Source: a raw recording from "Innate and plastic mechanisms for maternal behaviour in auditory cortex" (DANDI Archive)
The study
The authors image calcium in excitatory or inhibitory neurons of the auditory cortex of female mice while playing pure tones, recorded pup distress calls, and calls morphed to be faster or slower. They ask how much of the cortex's sensitivity to pup calls is innate and how experience with pups and oxytocin shape it.

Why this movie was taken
It is one of many recordings in the collection and was not chosen for what it shows, so it may be uneventful. NV33 is a pup-naive virgin female, filmed in vivo before co-housing with a mother and litter. Pup calls morphed in inter-syllable interval were played; the session name suggests versions of call 61f, listed as a prototype, but sound times are not stored. Single grey panel: two-photon imaging of a calcium indicator (type not recorded) in inhibitory neurons; a cell brightens as calcium rises with firing. The clip runs 0 to 58.11 s, 228 frames about 0.26 s apart, from raw frames 462-695 of 2020. Each frame is a running mean of 7 raw frames (1.8 s) with spatial smoothing, so brief events are blurred. Contrast is fixed; motion and bleaching are not corrected. Fine flickering grain is photon noise. Scale not recorded; the picture may be rotated or mirrored.

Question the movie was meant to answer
Do inhibitory neurons in a pup-naive female change in brightness while morphed pup calls are played, and if so which cells and when?

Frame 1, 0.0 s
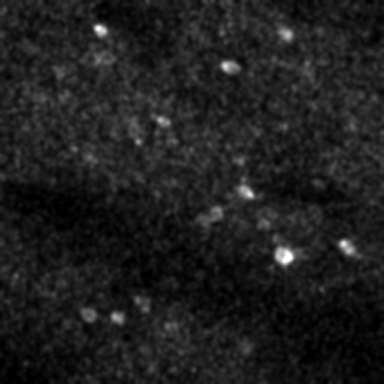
Inhibitory neurons in this naive female's auditory cortex are scattered through the imaged plane at very different resting brightness. These GABA-releasing cells are a minority of cortical neurons. In other work, parvalbumin cells receive thalamic and local excitation and quickly limit their neighbours' firing, somatostatin cells act more on dendrites, and VIP cells often inhibit other interneurons; the subtypes are not distinguished here. When an interneuron fires, calcium enters through voltage-gated channels and the indicator brightens, then decays over a longer time than the spikes themselves.

Pup distress calls are trains of syllables, and the experiment changes the gaps between them, asking whether inhibition is tuned to call tempo before any maternal experience. Studies of naive virgins suggest that inhibition is poorly matched to call-evoked excitation, and that oxytocin and pup exposure adjust it.

About a dozen somata stand out now, the brightest a rounded cell beside fainter neighbours. Some dimmer cells appear as rings, as expected when the indicator is excluded from the nucleus. The faint haze is probably neuropil and out-of-focus cells, and the dark bands are probably shadows of overlying vessels. One frame cannot separate high firing from strong indicator expression, so this is only the reference for later changes.

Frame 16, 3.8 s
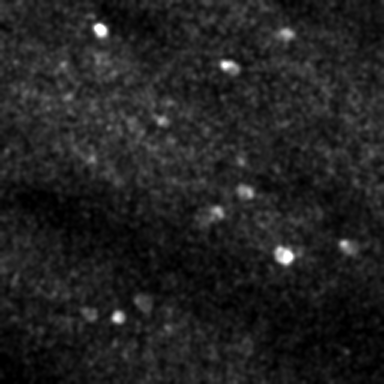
Several interneurons become more active here, mostly on their own schedules. A small cell in the hazy upper region brightens to a peak near 1.3 s, then fades to about its starting level by 3.1 s. That rise and slower fall fits a short burst of spikes followed by calcium clearance and indicator unbinding, although the 1.8 s averaging hides the true onset. As it fades, the round cell near the upper edge brightens from about 2 s and is roughly 60% brighter by 3.8 s. The oval upper-middle cell rises with it, gaining about 45% by 3 s, but is already falling by 3.8 s. The compact lower cell also climbs over the last second or so, while two cells near the brightest soma dim.

Cells hold their positions while changing in opposite directions, which argues against bleaching or a uniform brightness change, though slight focus shifts could still alter single cells. The round and oval cells may briefly share input; the rest probably reflects different inputs or ongoing spontaneous firing. Without sound times, none of it can be assigned to a pup call.

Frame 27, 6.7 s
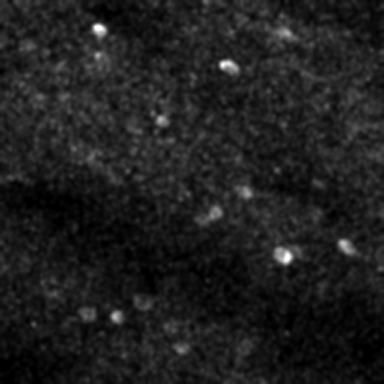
The compact lower interneuron probably completes a short burst. It brightens by about 80% over its level a second or two earlier to a peak near 4.9 s, then falls back to about that level by 6.4 s while staying round and in place, as expected when calcium is cleared after spiking. The round upper-edge cell holds near its maximum until about 5.6 s, then loses about a fifth by 6.7 s, so its firing is probably easing too.

The neuropil haze in the upper tissue brightens by about a fifth around 4-5 s and subsides by 6.7 s. A small spot of soma or process within it peaks near 5 s, and the faint cell just below the round cell peaks at 5.6-6.1 s. Shared drive such as a sound could produce this overlap, but a single occurrence cannot show that.

Over the last second a soma absent before appears in the lower tissue, dim neighbours show clearer nuclear rings, and the upper-right cell changes from compact to streak-like. Calcium does not reshape a soma, so slight brain movement in depth probably contributes to these late changes.

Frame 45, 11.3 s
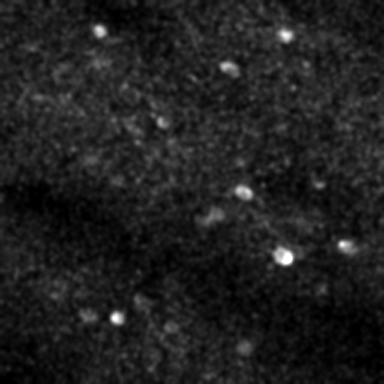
The imaged plane is probably sliding slowly through the tissue over these seconds, and this accounts for much of the apparent change in activity. The soma that had appeared in the lower tissue is nearly gone by about 9 s, while another lower soma, not visible at 6.7 s, emerges from about 7 s and stays clear to 10.8 s. The upper-right cell turns from a streak back into a compact body, and a ringed cell near the centre loses its dark nucleus as it dims. This supports the earlier suspicion of depth movement.

The interneuron just above that ringed cell brightens steadily from 6.7 to about 9.7 s, then holds. A sustained run of spikes could keep calcium high this way, but its outline also fills from a ragged patch to a full oval, so it may simply be coming into focus. The compact lower cell is a better candidate for real firing: it brightens mainly after 10.5 s while keeping its shape and place. The brightest soma and the upper-right cell also gain from about 8 s, hinting at shared input, but shared movement could do the same.

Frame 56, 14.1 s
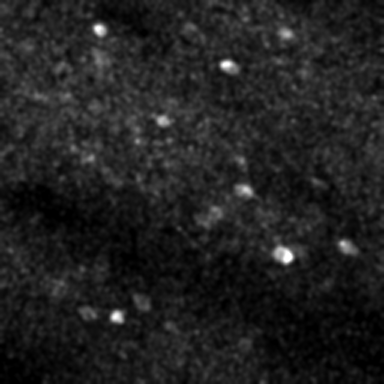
The imaged plane probably keeps sliding, but a few interneurons still make plausible calcium changes of their own. The compact lower cell climbs to a second peak near 12-12.5 s, then drops by about 15% to a bright plateau by 13.3 s, consistent with continued but weaker firing or slow calcium clearance.

The oval cell in the upper middle holds steady until about 12.3 s, then brightens by about 30% through 14.1 s, most strongly at one end, where cytoplasm may be thickest beside the nucleus. Its outline and place hardly change, so a run of spikes is a reasonable reading. The small cell below it, in the haze, also brightens after about 12.8 s, but it gains a lateral extension, so focus may contribute. The surrounding neuropil haze begins to rise with them after about 13.3 s, some ten seconds after its previous rise, so shared input to this part of the field is possible.

Elsewhere the upper-right cell fades from about 12.8 s and blurs, and the central cell that had filled to a full oval shrinks to a flatter patch as it dims. That reversal makes focus the likelier cause of its earlier rise. Two faint lower somata fade while another gains a clear oval outline, again suggesting depth movement.

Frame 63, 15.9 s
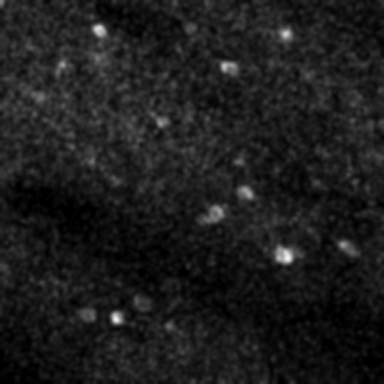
The shared activity suspected in the upper tissue probably crests and ends. The neuropil haze peaks near 14.6-14.8 s, about ten seconds after its first crest, then falls by about a sixth by 15.9 s. The bright end of the oval upper-middle interneuron fades steadily from just after 14.1 s, and the small cell below it in the haze fades from about 14.4 s. Calcium being cleared as common input eases would do this. A small spot farther out in the haze brightens and dims with it. However, the oval cell now shows a darker notch, probably its nucleus, so depth movement may explain part of its loss.

The ringed cell near the centre points to movement too: its bright rim and dark nucleus return by about 15.4 s, reversing their earlier loss. Calcium could brighten the rim, but a sharper nuclear outline fits the plane moving back through the cell's middle. The upper-right cell likewise tightens from a blur into a compact spot. The compact lower cell holds its plateau to about 15.1 s, then starts to dim. Two crests ten seconds apart would suit repeated sounds, but are too few to establish a call response.

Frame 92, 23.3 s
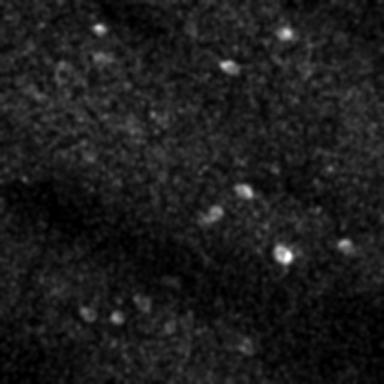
The compact lower interneuron has probably stopped its sustained firing. It dims sharply between 15.9 and 17.2 s and stays low through 23.3 s, keeping its round shape and place. This fits calcium being cleared once spiking eases, and it supports the earlier reading of a real active period, although a small focus shift could contribute.

The interneuron just above the ringed cell, the elongated cell beyond the brightest soma and the upper-right cell all look weaker around 17.2 s. The elongated cell recovers by about 19.5 s, the one above the ringed cell by about 20.7 s, and the upper-right cell by about 22 s. Renewed firing at staggered times could explain this, but depth movement clearly continues. The ringed cell loses its dark nucleus, a faint new soma appears in the lower tissue from about 19.5 s, and a nuclear ring emerges in the upper haze by 23.3 s. The partial, staggered recovery therefore does not establish a shared call response.

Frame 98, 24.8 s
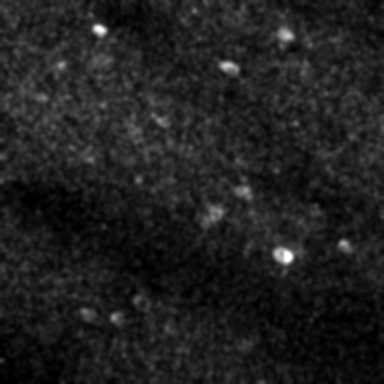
The round upper-edge interneuron is the best candidate for renewed firing. It is little changed until about 24.1 s, then brightens by about 60% through 24.8 s in the same place. Calcium entry during a spike burst would give such a rise, but the 1.8 s averaging blurs its onset and the cell also looks slightly fuller, so focus may contribute. The upper neuropil haze begins to rise at the same moment, and this is its third rise, each about ten seconds after the last. Common input to the round cell and its surroundings is therefore plausible, as a regularly repeated sound would provide.

Depth movement probably explains most other changes. The ringed cell that had just emerged in the upper haze opens into an arc and shrinks to a compact spot by 24.6-24.8 s, as if the plane left its nucleus and now cuts the edge of its cytoplasm or a process, though that spot also brightened with the two earlier haze rises. A lower soma conversely gains a dark nucleus, while two faint lower somata fade. The interneuron above the central ringed cell dims from about 23.8 s as its outline turns ragged, so its recent recovery may also have been focus rather than firing. The oval upper-middle cell has barely changed yet.

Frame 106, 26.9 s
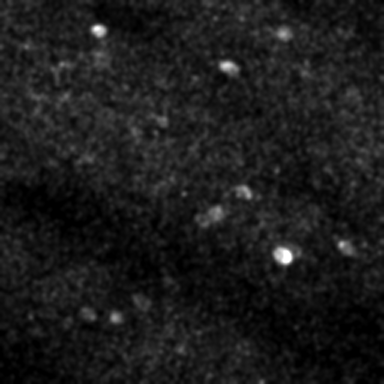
The round upper-edge interneuron keeps adding calcium to a peak near 26.1 s, then loses about a fifth by 26.9 s, as expected when a burst ends and calcium is cleared. Its outline softens too, so focus may share in the loss.

Its neighbourhood follows a similar course. The upper neuropil haze crests near 25.4 s and is close to its starting level by 26.9 s. The compact spot in the haze peaks at 25.6-26.1 s and fades within a second, and the small soma nearby makes a weak, brief rise. The oval upper-middle cell gains about a quarter by 26.1 s and then eases. This is the third such rise, about ten seconds after the second, so a shared response to repeated sounds is now a reasonable guess.

Depth movement is still present: a thin, process-like extension appears beneath the compact spot, the brightest soma loses its dark cleft as it brightens, the lower ringed soma fills in, and the interneuron above the central ringed cell regains a clear, arc-shaped rim. The upper-right cell gradually dims. Movement can therefore explain single cells, though it need not explain a rise that spreads through the haze.

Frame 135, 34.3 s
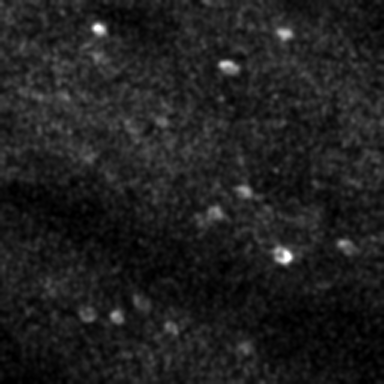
The round upper-edge interneuron probably finishes clearing calcium from its earlier burst, then fires again. It keeps dimming until about 29.4 s, then brightens by 31.7-33 s and stays bright in nearly the same place. The compact lower cell also looks somewhat brighter by 34.3 s, still far from a clear second active period. Shared input could raise both, but the plane is still moving.

That movement shows best in the brightest soma, which opens gradually from a filled body at 29.4 s to a ring around a dark nucleus by 33-34.3 s. Calcium loss would dim the cell rather than hollow it out. One lower soma emerges around 28-29 s and later weakens, another appears by 33 s, and a third gains a ring, so these probably enter focus rather than start firing.

The interneuron above the central ringed cell fills and brightens to about 30.7 s, then flattens as it fades, so firing and focus cannot be separated there. The upper neuropil haze stays low for most of this span and starts to rise only after about 33.5 s, so the round cell's rise from 29.4 s precedes any shared change.

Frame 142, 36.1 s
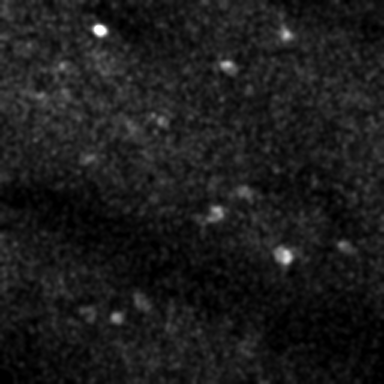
The round upper-edge interneuron probably fires more strongly, because it brightens quickly between about 34.3 and 34.8 s and then climbs slowly to 36.1 s, without the decline expected once spiking eases. Its body also looks fuller, so part of the gain may be focus. That step coincides with the crest of the upper neuropil haze near 34.8 s, the fourth at roughly ten-second spacing, and the haze then subsides by 36.1 s. The recurrence strengthens the case for input arriving at regular intervals, such as repeated calls, although the round cell was already bright before this rise.

Most other cells change structure, which points to the plane moving in depth. The brightest soma largely loses its dark nucleus as it dims, as if the plane now grazes cytoplasm above or below it. The upper-right cell narrows and shows a short extension, probably the base of a dendrite. The central ringed cell gains a curved rim, while the interneuron above it and the oval upper-middle cell fade. Two faint lower somata almost disappear, and small patches sharpen in the upper haze, probably cell edges or neurites coming into focus.

The compact lower cell stays round and does not climb further, so its slight earlier rise has not become another active period.

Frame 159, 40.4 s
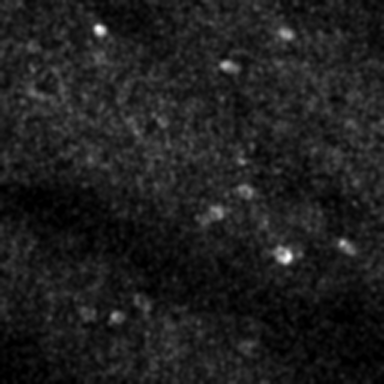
The round upper-edge interneuron probably eases its firing and then starts again. It holds bright to about 36.9 s, dims to a low near 38.4-38.9 s, and partly recovers by 40.4 s in the same place. Calcium clearance followed by a new burst would do this, but the dip is widely shared: the brightest soma, the oval upper-middle cell, the elongated cell and the interneuron above the central ringed cell all reach their lowest values so far between about 37 and 39 s. A brief loss of focus or a common lull in activity is therefore a real alternative.

Depth movement shows in that interneuron above the ringed cell, which tightens from a blur into a round body by 38.4 s and then gains a nuclear ring, so its brightening is probably focus. A thin process, probably a dendrite, briefly appears beside the brightest soma near 37.6 s, and the upper-right cell loses its extension and becomes oval.

The elongated cell thins near 37.6 s, then brightens steadily to 40.4 s. Firing may contribute, but its outline also fills. The compact lower cell changes little, and the upper haze stays low until about 39.5 s, rising only slightly at the end.

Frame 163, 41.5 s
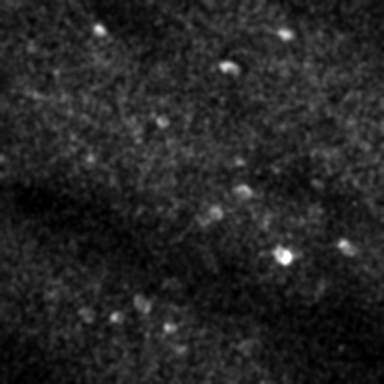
The imaged plane probably makes another depth step around 41 s, bringing several interneurons and their processes into view together. A compact soma absent at 40.7 s emerges in the lower tissue at 41.0 s and brightens through 41.5 s. A burst in a previously dim cell could do this, but thin processes, probably dendrites, appear at about the same time beside the brightest soma and below the pale neighbour of the central ringed cell. The cell just above that ringed cell changes from a ring to a cap-like arc, and the large dark-centred outline in the upper haze breaks up.

The brightest soma, the upper-right cell, the oval upper-middle cell and the small soma in the haze all gain brightness, and the haze itself brightens by nearly a fifth. Shared excitation is possible, but the oval cell also becomes arc-shaped, and the round upper-edge cell dims by about a fifth instead of continuing its recovery. This rise also comes only about six seconds after the last haze crest, breaking the ten-second spacing of the earlier ones. It therefore fits movement or spontaneous network activity better than another evenly spaced call.

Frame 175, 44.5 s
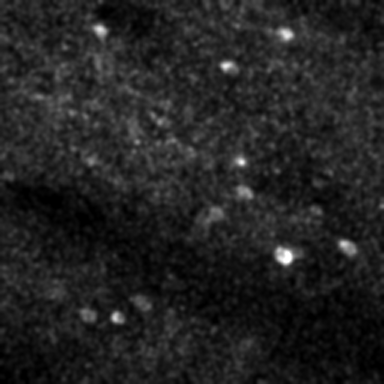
The upper-right interneuron makes its strongest rise so far. Already climbing at 41.5 s, it reaches about twice its 40.7 s level by 42.8 s, then eases by almost a fifth by 44.5 s. A burst followed by calcium clearance would do this, though a thin process, probably a dendrite, shows beside it near 44 s, so focus may contribute. The small cell or process above the interneuron beside the central ringed cell is another candidate for firing: it climbs steadily from about 41.5 s to a peak near 44-44.3 s, more than doubling, with little change of place.

The compact lower cell rises by about half from 41.5 to 43.3 s and then holds, perhaps another active period, but a faint neighbouring soma rises and fades alongside it, so focus may contribute to both.

The lower soma that emerged at 41 s peaks near 42 s, weakens abruptly by 43 s and is gone by 43.5 s. Its lifetime of about 2 s nearly matches the averaging window, so a brief depth excursion fits better than a burst with slow calcium decay.

Depth movement clearly continues: the arc-shaped oval cell contracts to a compact body, and branching processes appear around the ringed cell's pale neighbour. The upper haze stays raised throughout while the small soma in it fades, so shared activity and movement remain mixed.

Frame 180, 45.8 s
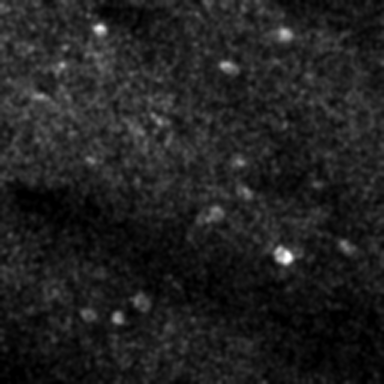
The burst suspected in the small cell above the central pair is probably over, or the plane has left it. It fades by about half between 44.5 and 45.8 s and is still falling, softening only a little as it dims. Calcium clearance can account for most of this, with some loss of focus.

The elongated cell beyond the brightest soma dims, most clearly after 45.3 s, and the interneuron above the central ringed cell fades too. The compact lower cell loses about a quarter, most of its recent gain, and the upper-right cell keeps falling and softens. Falling calcium could do all this, but other cells reveal depth movement at the same time: the faint lower soma rounds up around a dark nucleus, and the central cell regains its ring.

The upper neuropil haze instead rises again to a crest near 45.6 s, about eleven seconds after the crest at 34.8 s, and a small spot and a thin arc beside a dark, probably nuclear or vascular, gap brighten with it. This restores the roughly ten-second spacing that the rise at 41 s had broken. Neurites responding to regular input are a reasonable guess, although most somata are dimming rather than joining in.

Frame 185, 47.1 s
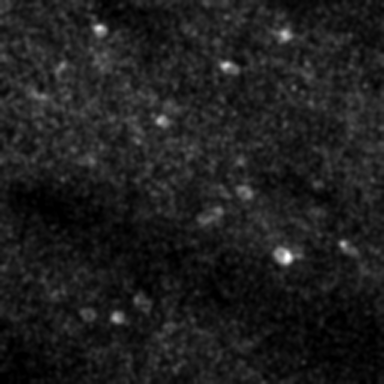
The small soma in the middle of the upper haze either begins firing or enters the imaged plane. It is a faint, irregular streak at 45.8 s, gathers into a spot by 46.3 s, and is a round, brighter body from 46.6 s that holds to 47.1 s, about twice as bright. Calcium entry could raise it this quickly, but spiking would not round up a streak, so focus probably contributes much of the gain.

Other cells support a depth step at the same time. The brightest soma opens around a darker centre and shows a short side extension, the faint lower soma hollows into a ring, and the elongated cell tightens to a bright end with a tail. The central ringed cell flattens and merges with its pale neighbour, while the cell above it fills to a clear oval. The small cell above that pair keeps fading.

The haze falls by about a fifth, and the spot and arc within it dim too, with the spot stretching into a short process. They are probably neurites whose calcium follows the surrounding neuropil, though loss of focus may add to the change. The round upper-edge cell eases slightly and the compact lower cell barely changes, so if the haze crest reflected a call, these cells did not join it.

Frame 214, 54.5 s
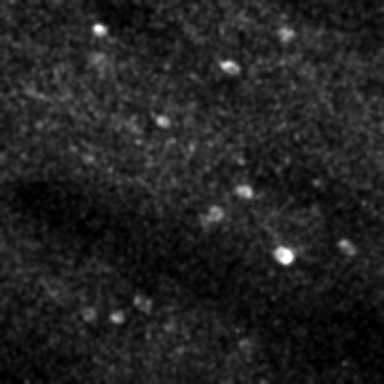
The round upper-edge interneuron probably fires a strong, short burst. It stays weak until about 52.0 s, roughly doubles to a peak near 53.5 s, and has lost about a fifth by 54.5 s, compact and in the same place. Rapid calcium entry followed by clearance would do this, although its outline also tightens. Since the upper haze has hardly changed by 53 s, this burst probably has its own cause.

The small soma in the upper haze peaks near 48 s and fades from about 49.7 to 52-53 s, with a short, process-like extension showing beside it, then returns as a bright oval by 54.5 s. Its outline changes with its brightness, so firing and focus remain inseparable.

By 54.5 s the brightest soma, the elongated cell and the interneuron above the central ringed cell also gain, and the surrounding haze starts a new rise after about 54 s, close to ten seconds after its previous one. Shared excitation, perhaps by another sound, is possible. However, fine neurite-like fibres sharpen in the haze, the brightest soma loses its dark centre, and the upper-right and compact lower cells do not gain. Depth movement probably contributes, and a call response remains unproven.

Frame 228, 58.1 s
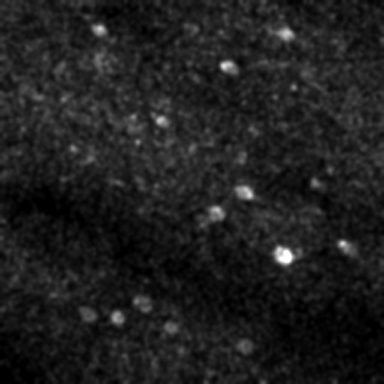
The shared rise in the upper tissue crests and subsides. The neuropil haze peaks near 55.6 s, about ten seconds after the previous crest, and is back to its earlier level by 56.8 s. The small soma within it brightens to about 55.8 s and then fades, and a thin, neurite-like streak and a small spot near it follow a similar course. The compact lower cell also gains about 40% to 56.1 s before falling back, keeping its shape. The round upper-edge interneuron is already dimming from its burst; it makes a small rebound near 55.8 s and fades through 57.6 s as calcium is cleared. A common input of short duration would tie these together.

Depth movement continues. The brightest soma and the interneuron above the central ringed cell stay bright rather than joining the decline. A lower soma appears at 56.8 s and persists, two faint lower neighbours gain round outlines, and the elongated cell blurs near 55.8 s, then sharpens into a bright end with a tail.

The clip therefore supports separate calcium events in a few interneurons, chiefly the round upper-edge and compact lower cells, and a neuropil rise recurring about every ten seconds. Repeated pup calls are a likely cause of that rhythm, but no sound record confirms it.

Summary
Inhibitory neurons in this pup-naive female's auditory cortex release GABA to limit or time their neighbours' firing. When they spike, calcium enters and the indicator brightens, then fades as calcium is cleared. Over 58 s, a few cells brightened on largely separate schedules. The compact lower cell made a short event peaking at 4.9 s and a longer one that rose after 10.5 s, peaked near 12 s and was over by about 17 s, keeping its shape, so real firing is likely; weaker rises came at 42-45 and 55-57 s. The round upper-edge cell brightened at about 2-6.5 s, 24-27 s, 30-37.5 s and 52-55 s, with a partial recovery near 40 s, consistent with repeated bursts. The upper-right cell doubled by 42.8 s and a small cell above the central pair peaked near 44 s. The neuropil haze in the upper tissue rose and fell about every ten seconds, cresting near 4.6, 14.8, 25.4, 34.8, 45.6 and 55.6 s. Throughout, nuclear rings opened and closed, and somata and processes came and went, so the tissue was probably moving in depth, which explains many of the other changes.

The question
This movie answers the question partly. Some inhibitory neurons do change in brightness, most clearly the compact lower and round upper-edge cells. The best sign of a sound response is the recurring haze rise, shared by a small spot, probably a neurite or cell edge, within it. Even spacing is what regularly repeated calls would produce. Two other recordings of the same field in this female show haze rises at the same spacing and at the same point of the cycle counted from each recording's start. Single somata joined only some rises: the compact cell at 4.9 s and weakly at 56 s, the round cell at 24-26 s and near 35 s, the small upper-haze soma at 14.3 and 55.8 s. Several of their largest events fell outside the rhythm. The broad rise at 41-44 s began off schedule and coincided with structural changes. Because sound times are missing, a call response is probable for the haze but unproven, and any dependence on call tempo is not answered.

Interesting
1. The upper neuropil haze rises about every ten seconds while the lower tissue does not follow. It may report calcium in interneuron dendrites and axons driven by each call. Confidence in the rhythm is moderate to high and in a sound origin moderate. Sounds also trigger small, stereotyped body movements that can drive cortical activity in mice [PMC9905016], so arousal or movement is a rival cause, although soma shapes did not repeat with each rise. Aligning the full recording to sound times, with silent trials and video of the face, would separate these.

2. The compact lower cell stays bright for roughly 4-5 s around 11-15.5 s while its neighbours do not. It may receive persistent drive or belong to a subtype that follows arousal. Confidence in real activity is moderate, and in the cause low. Motion-corrected traces with pupil and running records, followed by subtype staining, would test this.

3. The round upper-edge cell bursts repeatedly, sometimes with the haze and sometimes, as at 52-53 s, before it. It may combine sound-driven and spontaneous firing. Confidence is moderate for the bursts and low for their cause. Trial-aligned responses to each call tempo, with a calcium-insensitive marker to remove focus shifts, would show which bursts are evoked.

